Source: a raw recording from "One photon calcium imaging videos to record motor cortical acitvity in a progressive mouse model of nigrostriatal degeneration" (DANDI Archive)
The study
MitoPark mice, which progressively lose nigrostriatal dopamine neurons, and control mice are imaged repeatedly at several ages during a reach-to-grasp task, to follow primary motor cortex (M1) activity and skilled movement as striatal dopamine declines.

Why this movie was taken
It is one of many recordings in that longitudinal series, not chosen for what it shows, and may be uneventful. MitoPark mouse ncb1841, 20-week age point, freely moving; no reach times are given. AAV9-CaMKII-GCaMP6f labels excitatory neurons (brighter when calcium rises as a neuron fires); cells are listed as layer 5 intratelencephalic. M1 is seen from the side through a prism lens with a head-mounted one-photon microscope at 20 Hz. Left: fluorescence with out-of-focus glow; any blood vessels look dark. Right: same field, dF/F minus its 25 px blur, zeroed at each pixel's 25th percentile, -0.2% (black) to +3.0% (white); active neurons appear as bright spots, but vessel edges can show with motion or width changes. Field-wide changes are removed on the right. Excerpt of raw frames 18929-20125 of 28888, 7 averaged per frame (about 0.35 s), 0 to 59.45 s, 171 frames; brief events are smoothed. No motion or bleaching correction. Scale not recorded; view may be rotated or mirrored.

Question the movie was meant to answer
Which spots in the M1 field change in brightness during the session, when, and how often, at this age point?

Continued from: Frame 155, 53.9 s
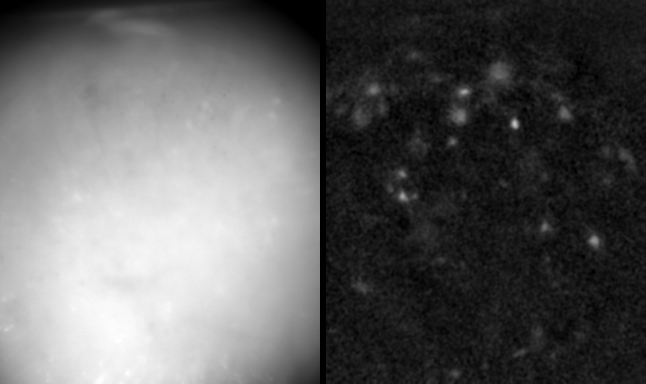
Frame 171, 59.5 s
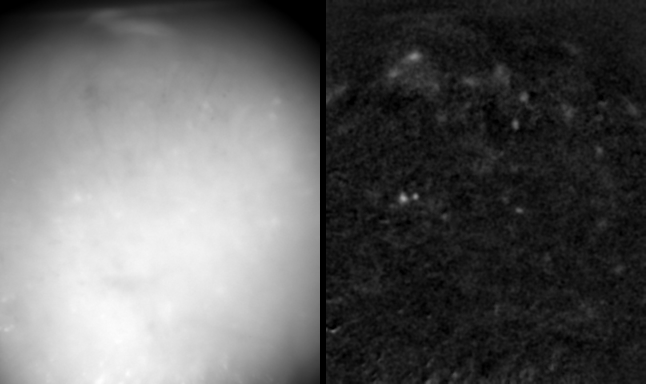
Firing concentrates into two M1 neurons, then runs down to sparse activity by the end of the excerpt. One is a member of the small mid-field cluster; the other is the neuron with the thin process, which had been slowing and now rebounds in a second bout. Both are far brighter by 54.9 s, while other cluster members, the flank group and most remaining active cells fade. A rebound cannot come from indicator decay, so renewed spiking is likely. Deep-edge streaks are still weak, so this is probably real divergence between the two cells and their companions. Both stay high at 55.6 s and dim gradually to 59.5 s, consistent with tapering firing.

A close neighbour of the cluster neuron brightens at 56.0 s, dips at 56.7 s and rises again to match it by 57.7 s as the first wanes, so the two have separate time courses. Two other mid-field cells fire briefly around 56.7–57.7 s.

A curved marginal band fades after 55.6 s, while an elongated signal on the other side declines slowly beside a diffuse patch. By 59.5 s a second spot has brightened nearby, which makes the signal seem to move. The tissue is displaced by only a fraction of a pixel then, so a handover between two out-of-focus cells is more likely than displacement.

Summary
Excitatory M1 neurons admit calcium when they fire, and GCaMP6f reports this with a lag, so bright somata mark recent spiking. Activity began sparse (0.0 s), about ten scattered cells were active together at 7.0 s, and these had faded to about half by 8.4 s. Firing then moved among changing small sets. The busiest period was about 24–31 s, when typically 10–15 spots were above about 1% at once and at least six cells peaked together near 26.9 s. The tissue was held shifted sideways during most of it, which may exaggerate weak spots, but strong cells rose and fell separately while the shift was steady. Some neurons stayed raised for several seconds, such as a mid-field cell from about 14.3 to 21 s and marginal and deeper cells from about 25 to 33 s, probably by repeated spiking; others were lit for under a second or two. Dominance changed hands repeatedly (31.5, 36.0, 38.1–40.6, 44.8, 49.7 and 54.9 s), and one neuron dominant at 49.7 s rebounded to dominate again at 54.9 s. Activity was sparse again by 59.5 s. Neighbours often overlapped but rose and fell separately. Thin processes lit with somata near 13–15 s and near 50 s were probably apical dendrites. Shared drive during movement is possible, but behaviour was not shown.

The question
Partly answered. Compact somata in the upper and middle field changed most, while the deepest tissue, where background glow also dilutes dF/F, gave few convincing cells. Of about 145 spots exceeding about 1% outside the field edges and the deepest tissue, roughly one in five had repeated bouts and most had one; the median bout lasted about 2.4 s. Examples that recur are a marginal soma (15–22 and 25–36 s), a deeper soma (16–33 s in several bouts, then 37–48 s with a rebound at 44.8 s), a flank soma (26.9, 33.2 and 40.2 s), the neuron with a process (29.0, 50.4 and 55.3 s), a mid-field soma (11.2, 37.1 and 43.8 s), and the cell bright at 0.0 s, again at 47.6 s. Averaging hides brief events, close neighbours can merge, and displacement, soft patches and vessel edges leave weaker spots uncertain. One excerpt from one animal cannot show a dopamine effect: with the same measure, a 20-week control excerpt had a similar mean number of active spots (about 6.5 against 6.3), while another 20-week MitoPark excerpt had under one.

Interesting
First, some neurons stayed raised for 4 to about 10 s while close neighbours fired briefly. This could reflect sustained cell-specific drive or intrinsic excitability. I am fairly sure of the durations but not of the cause. Motion-corrected, deconvolved traces aligned to behaviour, compared with controls and younger ages, would test it.

Second, somata and thin processes toward the presumed pia brightened and faded together near 13–15 s and most clearly near 50 s, when the tissue was almost still. In visual cortex, layer 5 trunk and tuft signals are also strongly coupled to the soma (PMC6974354). Back-propagating spikes or dendritic excitation could cause this. I am moderately confident that these are dendrites. The line beside the neuron bright at 12–14 s is less secure, because it runs along a probable vessel and follows tissue displacement. Sparse labelling with two-photon imaging of soma and dendrite would test it.

Third, active cells spread from near the presumed pia to well below it, although they are listed as layer 5. The CaMKII-driven label may include other layers, or the window may cover only part of the cortical depth. I am sure of the spread but unsure of the layers, because scale is absent. Post-mortem histology with layer markers and a registered prism position would settle this.

